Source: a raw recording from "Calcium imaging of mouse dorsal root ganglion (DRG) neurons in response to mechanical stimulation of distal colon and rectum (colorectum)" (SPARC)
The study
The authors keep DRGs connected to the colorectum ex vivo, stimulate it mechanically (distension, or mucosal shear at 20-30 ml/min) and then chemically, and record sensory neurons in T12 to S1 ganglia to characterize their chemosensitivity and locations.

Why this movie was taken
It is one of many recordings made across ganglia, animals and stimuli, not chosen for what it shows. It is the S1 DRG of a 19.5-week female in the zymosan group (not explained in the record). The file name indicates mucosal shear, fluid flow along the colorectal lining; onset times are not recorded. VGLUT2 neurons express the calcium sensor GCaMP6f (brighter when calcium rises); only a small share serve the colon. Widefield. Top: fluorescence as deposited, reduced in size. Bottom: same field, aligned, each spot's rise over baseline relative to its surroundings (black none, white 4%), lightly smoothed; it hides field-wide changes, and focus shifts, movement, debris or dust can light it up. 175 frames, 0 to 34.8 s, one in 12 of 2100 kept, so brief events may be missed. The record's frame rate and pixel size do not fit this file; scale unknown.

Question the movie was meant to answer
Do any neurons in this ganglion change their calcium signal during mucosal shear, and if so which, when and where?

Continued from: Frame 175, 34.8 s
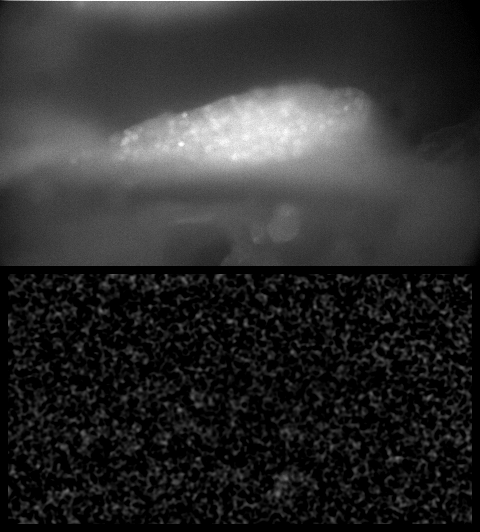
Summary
The S1 ganglion houses the cell bodies of sensory neurons, a few of which should reach the colorectum. In other work, mechanical force on such endings triggers spikes that travel to the soma and open calcium channels, which GCaMP6f reports. One neuron in the middle of the ganglion starts with a faint signal that fades by about 1.4 s, perhaps left from earlier spikes. The ganglion is tugged about once a second between 6 and 10 s without a convincing response. From 12.8 s that neuron takes in calcium, reaching about 5% above its surroundings near 14.0 s. It rises again at 16.2 s to almost 6% near 17.0 s, partly recovers by 18.4 s, peaks again near 19.6 s, and is lost in noise by about 22.0 s. A smaller rise peaks at 23.2 s, and weak ones follow near 25.0, 27.2 and 33.5 s. These rises probably reflect repeated bursts of spikes, with pumps and stores clearing calcium between them. The other signals mostly follow small displacements or three episodes in which the whole field, empty bath included, lost about a tenth of its light.

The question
The movie answers this partly. One neuron, in the middle of the ganglion, clearly changed its calcium signal between 12.8 and 24 s. The compact spot at 16.0 s shows it best, the weak remnant at 21.4 s shows clearance, and it is absent at 34.8 s. Its fixed place, soma-like shape and independence from movement and lighting make calcium entry the best explanation. A second cell, a few soma widths toward the blunt end, may have responded weakly at 22.2-24.2 s; a cell at that place responds in another shear recording of this ganglion, which makes it more credible. The streak that became two-lobed beside the brightest soma at 31.4 s is probably displacement, so I do not count it.

Whether shear drove the main response is unresolved. Onset is unknown, and the same cell also shows repeated calcium rises in a recording of this ganglion during probable distension. Earlier work with this preparation found afferents responding to both shear and distension absent from S1 (PMC6513768), so this cell is either an exception or fires on its own. Frame sampling and noise could hide weak or brief responders.

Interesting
1. The responder's rises began at irregular intervals of about 2-4 s and became smaller, with a trace of activity before them. This could mean pulsing force on an adapting ending, or ongoing irregular bursting. Confidence in repeated rises is high, in a rhythm low. Full-rate traces, logged flow and pressure, and repeated shear with no-flow controls would test it.

2. The brightest soma gave no convincing calcium transient, while the responder barely stood out at rest. Resting brightness may reflect sensor expression or raised resting calcium, not recruitment by the stimulus. I am moderately confident it does not predict response here, from one cell. A calcium-insensitive reference fluorophore and a final high-potassium challenge would help.

3. The ganglion was jerked about every 1.1 s between 6 and 10 s, moving more than the tissue outside it, and then settled before the neuron responded. Flow pulses, gut contraction or handling might pull on the attached nerve. The movement is fairly certain, its source a guess; filming the colon simultaneously, with and without a muscle relaxant, would test it.

